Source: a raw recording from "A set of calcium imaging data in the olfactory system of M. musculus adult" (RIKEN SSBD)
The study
In vivo two-photon GCaMP imaging of sensory neurons, their axon terminals in glomeruli, and mitral/tufted cells, comparing activity under different nasal airflows and during odors at several dilutions.

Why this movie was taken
It is one of a series with benzaldehyde/ethyl hexanoate mixtures under continuous or periodic airflow. Here the label reads 'BZehx10000', taken as a 1:10000 mixture (proportions unknown), with continuous airflow replacing sniff pulses (inferred from 'Con'); the odor itself may be pulsed. The target is olfactory bulb mitral/tufted cells, inferred to be dendrites in glomeruli; GCaMP variant not recorded. Both panels show the same 509 x 24 µm strip (0.66 µm per pixel, enlarged 3x). Top: gray fluorescence, fixed contrast, lightly smoothed. Bottom: dF/F against the 41-46 s mean, 4 µm blur, detector offset not subtracted: black no change, red +30%, yellow +80%, white +150% or more, blue -25%, cyan -50%. 188 frames, 0.106 s apart, each the mean of 3 scans, cover 41.0-60.8 s of a 315 s recording. Stimulus times were not recorded; the first of six presentations is inferred to start at about 48 s. No motion or bleaching correction; no clock is printed.

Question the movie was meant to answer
Does fluorescence change along the strip around the inferred odor time under continuous airflow, and if so where, when and in which direction?

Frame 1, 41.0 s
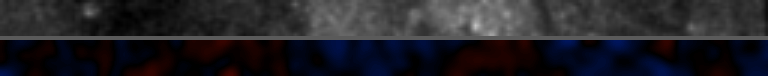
Mitral and tufted cells, the output neurons of the olfactory bulb, are at rest here, before the inferred first odor at about 48 s. Each typically sends one apical dendrite into a single glomerulus, where its tuft receives glutamate from the axons of sensory neurons that share one odorant receptor. Local periglomerular and short-axon cells can inhibit those axons and tufts, so an odor can either raise or lower a glomerulus's output. GCaMP reports the calcium that enters during spikes and synaptic drive.

The strip probably crosses several glomeruli. Two adjoining brighter stretches of neuropil near the middle, each roughly 80 µm wide, fit neighboring dendritic tufts, and the dimmer flanks may be weakly labeled tufts or tissue between glomeruli. Resting brightness reflects indicator level and focus as well as calcium, so it does not rank their activity.

Against the 41-46 s mean, the tissue shows only faint, patchy deviations of both signs, and no glomerulus-sized territory stands clearly apart. Single-frame noise or small spontaneous fluctuations would explain this. Steady airflow should remove the sniff-locked rhythm of odor delivery, so the test is which tufts the benzaldehyde/ethyl hexanoate mixture excites, suppresses or leaves unchanged.

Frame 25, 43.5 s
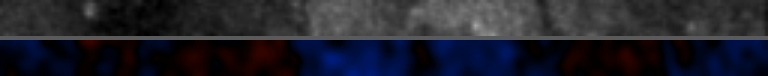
Before the inferred odor, the mitral and tufted tufts keep fluctuating around rest, with no sustained rise or fall. The flicker sometimes takes the shape of a glomerulus, though. Near 41.4 s the first of the two brighter tufts rises by about 5-7% across its whole width, while its neighbor stays near the mean, and by 41.7 s it is back slightly below. The largest swing is at the dim end of the strip beyond the long dim stretch: about 50 µm there rises by roughly 10% at 42.8-42.9 s and recovers at once. At 43.5 s both bright tufts sit about 5-7% below the mean together.

This weakens my earlier reading of single-frame noise alone, since independent pixel noise would rarely fill one territory. Probably some of it is spontaneous activity shared by sister cells of one glomerulus, which in other work are coupled by gap junctions and glutamate spillover. Small focus shifts from breathing could also do this, as motion is uncorrected. These swings set the bar: an odor response should be larger, or last longer.

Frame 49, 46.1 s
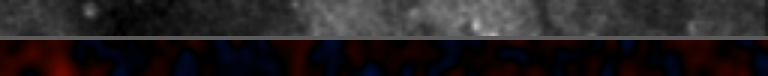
The mitral and tufted tufts are still at rest, and their small swings cancel out rather than building toward a response. At 44.0 s the second bright tuft rises weakly, by about 5%, across about 50 µm of its width while the first sits about 8% below its mean. By 44.4 s the second has dipped and the first is slightly above its mean. The first then climbs across its whole width to about 10% at 45.0 s, its largest resting swing so far, falls back, and nearly repeats this at 45.9 s. Both are close to the mean at 46.1 s.

Opposite signs in adjoining tufts argue against one shared brightness change. They would fit separate glomeruli, each with its own sensory input and local inhibition, fluctuating spontaneously. A breathing-related focus shift could still affect the two differently, because small bright structures in the second tuft also brighten at 44.0 s. The faint rise at one end of the strip at 46.1 s is no larger than these swings, so it is not evidence of odor.

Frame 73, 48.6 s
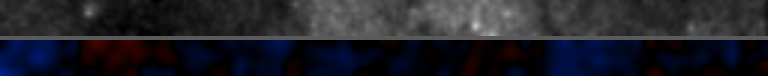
The mitral and tufted tufts show no odor response yet, though the inferred onset at about 48 s has just passed. Both bright tufts rise weakly at 46.5 s, but the first is below its mean by 46.9 s. The second tuft dips by almost 10% across its width at 46.7 and again at 47.8 s while the first stays near its mean. This reverses by 48.1-48.2 s, when much of the strip is slightly up. By 48.6 s the signal is mixed again, so neither direction persists.

The adjoining dim flank is also low at 47.8 s, but it has been a few percent down since about 46.5 s, even when the second tuft was above its mean. The dips therefore do look confined to one glomerulus, as activity shared by sister cells would be. Local inhibition, a lull in ongoing input or a local tissue shift could cause such brief dips, and nothing here separates them.

The onset time is itself inferred, so the odor may not have reached the epithelium. Receptor transduction, synaptic transmission and GCaMP's rise would add further delay. This quiet interval therefore cannot yet show that the tufts are insensitive to the mixture.

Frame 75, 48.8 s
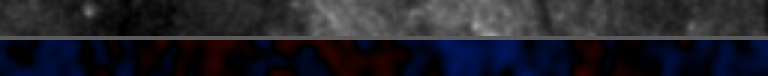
The mitral and tufted tufts still show no odor response that can be told from their resting swings. By 48.8 s the second bright tuft has dipped about 6% below its mean across most of its width, while the first is patchily and weakly up. At 48.7 s both were close to the mean, so this contrast is only one frame old and smaller than the dips of almost 10% before 48 s.

Local inhibition of the second tuft, reduced sensory input to it or a small tissue shift could each cause this. The small bright structure inside the tuft dims along with it, but that does not decide the matter: the structure is labeled too, so it would also dim if its calcium fell. Suppression by the mixture would have to deepen or persist in this tuft over the following frames.

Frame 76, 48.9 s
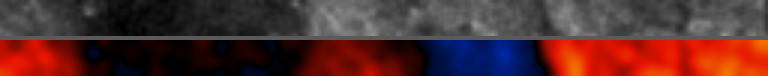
Mitral and tufted cells of several glomeruli now appear to be responding to the mixture, about 0.9 s after the inferred onset. Within one frame, calcium signal jumps by roughly 30-40%, and up to 50% in places, across about 150 µm of the flank beyond the second bright tuft, and by about a quarter at the opposite end of the strip. The first bright tuft rises less, perhaps 12%. The flank response far exceeds the resting swings, and neither a focus shift nor a shared brightness change would readily leave the dim stretch before the first tuft flat. Near-synchronous sensory input, driving bursts of spikes, probably explains the steep rise.

The flanks are therefore not simply tissue between glomeruli, as I had allowed: they probably contain responsive tufts that are dim at rest.

The second tuft falls further, to about 10% below its mean, with a sharp edge against the excited flank. That favors real suppression, by local inhibition or by loss of its own sensory input, although the dip is still close to the size of its resting ones. Persistence in the coming frames is the test for both signs.

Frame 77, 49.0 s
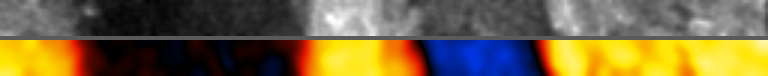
The mixture response is now strong and divided by territory: mitral and tufted tufts in some glomeruli are steeply excited, while an adjoining one is increasingly suppressed. Calcium signal in the first bright tuft jumps from about 12% above its mean to roughly 75% in one frame, catching up with the far flank and the opposite end, which average about 70-95%. Its lag of less than a frame may reflect weaker or later sensory drive. The part of the first tuft next to its suppressed neighbor rises less, about 50%, so the tuft's dendrites may not all be recruited equally.

The second tuft has deepened over three frames, from about 6% to 10% to 16% below its mean, well past its resting dips. Its edges are sharp beside strongly excited tissue whose scattered light should raise its signal, so a focus shift looks unlikely. Inhibition by periglomerular or short-axon cells, silencing ongoing activity, could explain this. So could an odor-driven fall in the tuft's own glutamate input, which in other work accompanied nearly all suppressed mitral/tufted calcium responses (PMC8059884). The dip deepens as the excitation rises, so no separate earlier source is needed. The long dim stretch remains flat.

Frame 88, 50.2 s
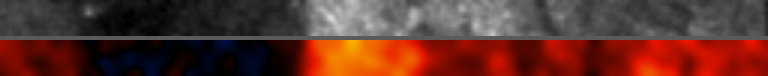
Mitral and tufted cells respond in pulses: excitation swells to peaks near 49.2 and 49.8 s, with a partial fall between them. The first bright tuft reaches about 120-130% on average at both, and 150% or more in its core, against about 95-110% in the flanks. It remains high at 49.5 and 50.0 s while both flanks fall, so its lag recurs and probably reflects different receptor or circuit timing.

The second tuft runs in counterphase: it is suppressed by about 20% at both peaks, twice its largest resting dip, returns to its mean near 49.5 and 50.0 s, then rises about 16% at 50.2 s as excitation elsewhere wanes. Phasic lateral inhibition followed by rebound fits, as does sensory input to this glomerulus that falls during each pulse and recovers afterward.

The spacing of roughly 0.6 s is hard to square with steady delivery: breathing or pulsed airflow may still modulate the odor, or local circuits may generate it. The flat stretch argues against a shared brightness artifact. The flanks lose about 40% or more of their signal in 0.2 s, so the indicator follows changes in drive on this time scale.

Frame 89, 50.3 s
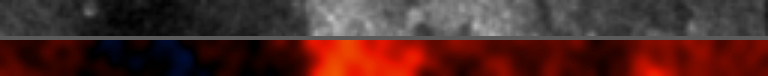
Mitral and tufted excitation is still draining away, with no sign of a third pulse. After peaks at 49.2 and 49.8 s, the next would peak near 50.4 s and should already be rising. Instead, the first bright tuft falls from about 48% to 32% above its mean, the far flank from about 16-24% to 8-15%, and the opposite end to roughly 7%. Sensory drive has probably weakened, leaving calcium to be pumped out and GCaMP to release it. The cycle could also just be lengthening, and a rhythm would rest on only two peaks.

The first tuft remains the most active, consistent with its later timing or larger peak. A small patch in the far flank also holds near 20-30%, perhaps dendrites that clear calcium more slowly.

The second tuft eases from about 16% to 11% above its mean, still beyond its resting swings of about 7% upward. Its overshoot is therefore not just flicker, and a rebound after suppression, or late sensory input, remains a good explanation. The long dim stretch stays near its mean.

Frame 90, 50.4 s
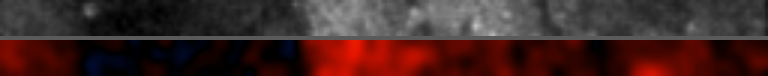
Mitral and tufted cells keep returning toward rest, and no third pulse has begun. The first bright tuft loses calcium signal again, from about 32% to 22% above its mean, across its whole width. Each step down is smaller than the steep losses between the earlier peaks, as expected if calcium extrusion and GCaMP unbinding, rather than new inhibition, now set the pace. Weak residual sensory drive could also slow the decline.

The small patch in the far flank fades more slowly and still reaches 20-25% at its brightest while the tissue around it sits at about 10% or less. Its persistence supports local dendrites with slower clearance or continued input, without separating the two.

The opposite end rises slightly, to about 9%, but that is within the resting flicker and does not show a new cycle starting. The second tuft is still about 9% above its mean, so its overshoot is fading over several frames rather than ending at once. The long dim stretch remains unresponsive.

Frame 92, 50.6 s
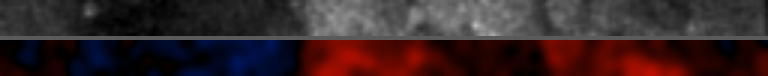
Mitral and tufted cells are settling unevenly after the mixture, and their flanks no longer move together. Calcium signal in the first bright tuft drifts down from about 22% to 15% above its mean, consistent with slow clearance or weak residual drive. The opposite end drops from about 9% to near its mean, confirming that its last rise was not a new cycle.

The part of the far flank beside the second tuft's border instead rises from about 5% to 12%, while its small patch stays a little brighter than its surroundings. This could be local late input: it is only one frame old, but somewhat larger than this tissue's resting swings. The second tuft settles a few percent above its mean, showing no renewed suppression.

The long dim stretch slips about 3-4% below its mean over two frames. Delayed inhibition is possible, but noise or a focus shift in such dim tissue could do this. My label of "unresponsive" is now provisional; a lasting dip would favor suppression.

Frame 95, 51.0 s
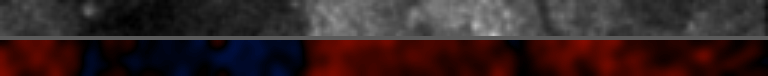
Mitral and tufted cells are close to rest after the mixture, but two small late changes stand out. The part of the far flank beside the second tuft holds about 13% above its mean from 50.6 to 50.8 s and is still near 10% at 51.0 s. Because it lasts several frames and exceeds this tissue's resting swings, weak late input to that territory is likely, or a slower group of dendrites there.

The long dim stretch looks mildly low. Its calcium signal has stayed roughly 3-5% below its mean in every frame since 50.6 s, while the tissue on both sides is above its mean. My "unresponsive" label probably holds for the excitatory phase: delayed inhibition or loss of ongoing input could lower calcium here, though each frame is barely outside the resting range.

The first tuft falls to about 10% by 50.7 s and then levels off, as expected when clearance nears completion. The far flank's patch fades into its surroundings, which fits slow clearance better than continued input. The opposite end climbs over three frames to about 8%, within its earlier flicker, and no other tuft joins it.

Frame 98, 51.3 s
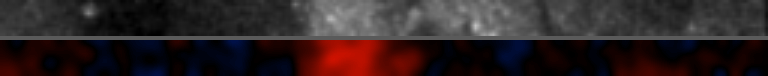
Mitral and tufted cells of the first bright glomerulus become active again on their own. Their calcium signal climbs from about 10% to roughly 20% above its mean over three frames, with the largest step at 51.3 s. The rise is confined to the roughly 45 µm farthest from the second tuft, where it reaches about 23%. The portion beside that neighbor stays near 10%, which, as at 49.0 s, suggests uneven recruitment within the tuft.

The opposite end and far flank meanwhile sink toward their means, and the second tuft returns to its own, with a very weak dip at its far border. A shared brightness change is therefore unlikely. This slow, solitary rise is unlike the steep pulses that also engaged the flanks. Weak late sensory input, release from inhibition or spontaneous activity shared by sister cells could each cause it. It reaches about twice the tuft's largest resting swing, although it starts from a raised level.

The opposite end's earlier climb now looks like flicker. The long dim stretch is only 1-2% below its mean, so its suppression remains tentative.

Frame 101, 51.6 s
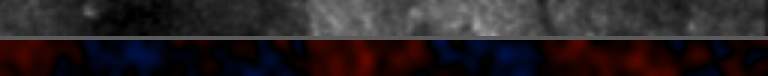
The mitral and tufted cells of the first bright glomerulus end their brief solitary activation. Where the rise was strongest, their calcium signal falls from about 20% above its mean at 51.3 s to roughly 15% at 51.4 s, 8% at 51.5 s and 6% at 51.6 s. Such a shrinking decline fits calcium clearance once the drive stops. The event was therefore a small transient, not the start of another strong pulse. Spontaneous activity or weak late input remain equally possible.

The part beside the second tuft, which barely joined the rise, holds near 10% through 51.4 s and then eases to 5% with the rest. This fits dendrites that stayed slightly active throughout more than a later wave of recruitment.

Near its far border, the second tuft keeps a patch about 20 µm wide some 3-4% below its mean through all four frames. Local inhibition of some dendrites could do this, but so could a small tissue shift.

The long dim stretch is back at its mean by 51.5 s, so its mild dip lasted about a second at most. The far flank's weak rise at 51.6 s is within flicker.

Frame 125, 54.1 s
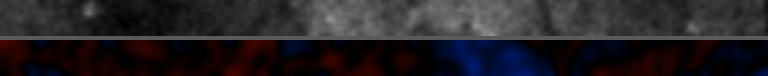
Mitral and tufted cells return to fluctuating rest, with no new pulse of strong mixture-driven excitation. The first bright tuft is the last to settle: it rises again across its whole width to about 12% at 51.8 s and to nearly 10% at 52.5 s, and stays near its mean in between. Coming after its 51.3 s rise, these are progressively smaller events in one glomerulus. Weak residual input would fit, and so would spontaneous activity, since the last is no larger than a resting swing. The far flank's outer end reaches about 9% at 52.0 and 53.0 s, and the opposite end does so at 53.3 s, but other tufts do not join. Spontaneous activity or noise in this dim tissue would explain these.

The long dim stretch is back around its mean, so its slight suppression either ended or was only flicker.

The second tuft dips by 8-9% at 54.0 s and about 5% at 54.1 s, while its neighbors stay near or above theirs. This is no larger than its dips before the odor and less than half of those at the two odor peaks. A lull in ongoing input, local inhibition or a small tissue shift could cause it; the tuft's small bright structure also dims, but it would do so in any of these cases.

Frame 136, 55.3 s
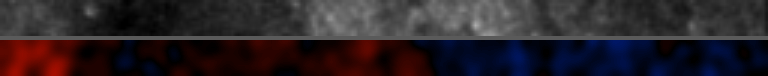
Mitral and tufted cells of separate glomeruli now take turns being weakly active, rather than repeating the coordinated mixture response. Calcium signal in the first bright tuft rises to about 7% at 54.3 s. At 54.8-54.9 s, about 60-65 µm of the far flank beside the second tuft reaches 8-10%, then returns to its mean by 55.1 s. This territory's sharp edge, and the earlier solitary rises of the flank's outer end, suggest the flank holds at least two glomeruli.

At 55.3 s the opposite end jumps from near its mean to about 14%, with the first tuft only slightly up and the far flank slightly down. At 48.9 s both flanks rose together and higher, so this looks more like spontaneous activity or local input than a new odor pulse, though it is one frame old and barely above the largest resting swing of this end.

The second tuft stays about 5% below its mean in most frames, even when its small structures are sharp again, as at 54.3 s. Focus alone therefore does not readily explain it; mild inhibition or lower ongoing input remains possible.

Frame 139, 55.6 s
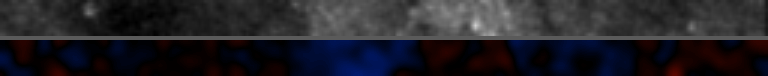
Mitral and tufted cells at the opposite end finish their brief activation, and no odor pulse follows. Their calcium signal falls from about 14% above its mean to roughly 5% at 55.4 s and to the mean at 55.5 s, where it stays. The flanks lost only about half their signal in 0.2 s after the mixture peaks, so noise in this dim tissue may have inflated the 55.3 s jump. A small spontaneous burst remains possible.

The two bright tufts swap sign. The first, weakly up until 55.4 s, returns to its mean at 55.5 s and by 55.6 s sits about 6% below it across its width. The second goes from about 4% below to its mean or just above. The switch falls at their shared border and the second tuft's bright structure stays sharp, which fits separate glomeruli fluctuating on their own. Opposed swings like this one also occurred before the odor, but so did shared ones, so they need no mutual inhibition. The first tuft's dip is within its resting range and one frame old, so it is not suppression by the mixture.

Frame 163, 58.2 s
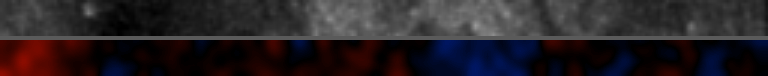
Mitral and tufted cells remain in weak, uncoordinated fluctuation, with no renewed mixture response. The first bright tuft's dip at 55.6 s did not last: by 56.0 s it is about 6% above its mean while the second tuft falls 10-11% below. At 56.2 s the opposite end rises to about 11% and the long dim stretch to about 8%, its largest rise so far, while the second tuft is back at its mean. Weak input shared by those two territories is possible, and so is chance.

The second tuft keeps dipping by 7-11%, at 56.0, 56.8, 57.4 and 58.0 s, and recovers in between without any strict rhythm. Its bright structure dims in some of these dips but is clear at 56.8-56.9 s, so focus does not account for them all, and fluctuating ongoing input to this glomerulus probably contributes. They are about half as deep as the dips at the two odor peaks and come without strong excitation elsewhere, so they do not undermine the suppression seen there.

At 58.2 s the opposite end reaches about 10% alone, probably spontaneous activity or noise, as at 55.3 s.

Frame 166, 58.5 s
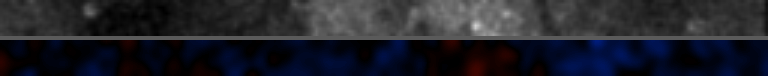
Mitral and tufted cells at the opposite end sustain a small solitary activation and then return to baseline. Their calcium signal is about 10-13% above its mean at 58.2-58.3 s, filling roughly 50 µm up to the small bright structure there, eases to about 8% at 58.4 s and is near the mean at 58.5 s. Three frames in one territory, while that structure stays fairly sharp, make pixel noise less likely than I allowed at 58.2 s; a spontaneous burst shared by sister cells, or weak local input, fits better. Even so, it is hardly larger than this end's swings before the odor.

The last step is steep for GCaMP decay alone. The first bright tuft and dim stretch also slip from slightly above to slightly below their means, so a small shift in focus or brightness may add to the drop.

The second tuft recovers from about 5% below its mean to just above it as its bright structure brightens, which renewed activity or better focus would both produce. The far flank drifts about 3-6% low, within resting swings, so it does not establish inhibition.

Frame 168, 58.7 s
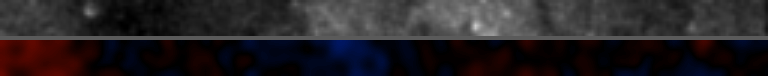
Mitral and tufted cells at the opposite end become weakly active again. Their calcium signal stays near the mean at 58.6 s, then steps up to about 8% at 58.7 s across about 50-60 µm, ending at the small bright structure. The same territory was active at 58.2-58.4 s, so its sister cells may share repeated bursts. The spacing of about half a second recalls the odor pulses and could reflect breathing-linked input, but two small events do not establish a rhythm. That structure is sharp at both 58.5 s (low) and 58.7 s (high), so focus alone does not explain the step, although noise could.

The first bright tuft sits about 4% low, mostly in the part farther from the second tuft, and the far flank recovers to its mean. Both shifts are within resting swings, so neither shows inhibition or a renewed mixture response.

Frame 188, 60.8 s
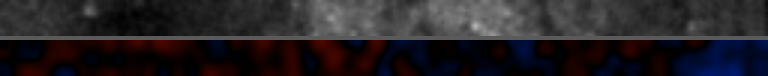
Mitral and tufted cells end the movie in weak, uncoordinated fluctuation, with no second mixture response. The opposite end's activity peaks at about 12% at 58.8 s and is back near its mean by 59.0-59.1 s, where it stays. No further bursts follow, so its suspected half-second rhythm does not continue.

The second tuft dips about 10% at 59.0 s, recovers by 59.3-59.4 s, and sits 6-10% low from 59.7 to 60.1 s before ending 1-2% below its mean. It averages about 4% below its starting level in these last seconds, as it has since about 54 s, so a little bleaching, slow drift or reduced ongoing input cannot be excluded. The far flank's outer end is about 5% low at 60.8 s, within flicker.

The secure odor response is therefore the pulsed excitation at about 49-50 s in the first bright tuft and both flanks, together with the second tuft's opposite response: about 20% down at each peak, then about 16% up at 50.2 s. No resting dip of this tuft exceeded about 11%. The cause of the suppression is open, because local inhibition and loss of its own sensory input would look alike here. The dim stretch showed no clear response.

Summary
Mitral and tufted cells carry the olfactory bulb's output. Each tuft gathers sensory input within one glomerulus, while local interneurons can inhibit it. The strip probably crosses several glomeruli. From 41 to 48.8 s their tufts fluctuated by about 10% or less around rest. At 48.9 s calcium rose abruptly in both dim flanks and weakly in the first bright tuft, which reached about 75% above its mean by 49.0 s. Excitation peaked near 49.2 and 49.8 s, at about 95-110% in the flanks and 120-130% in the first tuft (150% or more in its core), and fell partly between peaks as the flanks led the decline. The adjoining second tuft fell about 20% at both peaks, returned to its mean between them and overshot by about 16% at 50.2 s; the long dim stretch stayed near its mean. Excitation then drained, reaching about 10-15% in the first tuft by 50.6-50.7 s, consistent with fading drive and calcium clearance. Afterwards only small, mostly solitary rises appeared, such as the first tuft's at 51.3 s (about 20%) and 51.8 s, and the opposite end's at 55.3, 58.3 and 58.8 s (12-14%). By 60.8 s activity was again weak and uncoordinated.

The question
Yes for where, when and direction. Fluorescence changes about 0.9 s after the inferred onset. From 48.9 to about 50.4 s it rises strongly in the first bright tuft and both flanks, while the dim stretch stays nearly flat, which argues against a shared brightness artifact. The second tuft falls at both peaks, twice as deep as its usual resting dips. A second continuous-airflow recording of the same strip, with the file label's odor order reversed, repeats this pattern: two pulses, a second tuft about 20% down at each, then about 20% up. In the two periodic-airflow recordings the second tuft already swings by about 20-25% every 0.6 s before the odor, and the odor pushes it about 35% below its mean. Under continuous airflow that resting rhythm is absent, so the second glomerulus is probably driven by airflow pulses. Stimulus times are still unrecorded, so the odor's onset and form remain inferred.

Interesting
1. Excitation pulsed twice about 0.6 s apart despite supposedly continuous airflow, in both continuous recordings. Residual breathing, pulsed odor delivery or local circuit rhythm could explain it. The pulses are clear; a rhythm is uncertain from two peaks. Record respiration, nasal flow and odor concentration together, and image sensory axons to see whether the input already pulses.

2. The first tuft rose slightly later than the flanks, by less than a frame, and stayed high as they fell; in the repeat it lagged by about 0.1 s. Glomeruli may therefore differ in receptor affinity or circuit delay, so that timing carries odor information. Confidence is moderate. Test each component alone, at several dilutions, with faster imaging.

3. The glomerulus that follows airflow is the one the mixture suppresses. Airflow drives many sensory glomeruli to differing degrees (PMC13116878). The mixture may therefore suppress its airflow-driven input at the receptor, or neighbors may inhibit it in the bulb. Elsewhere, suppressed mitral/tufted calcium nearly always came with reduced glutamate input (PMC8059884). Confidence is high that the signal falls, low on the cause. Image sensory axons and glutamate in this glomerulus, then silence periglomerular or short-axon cells.

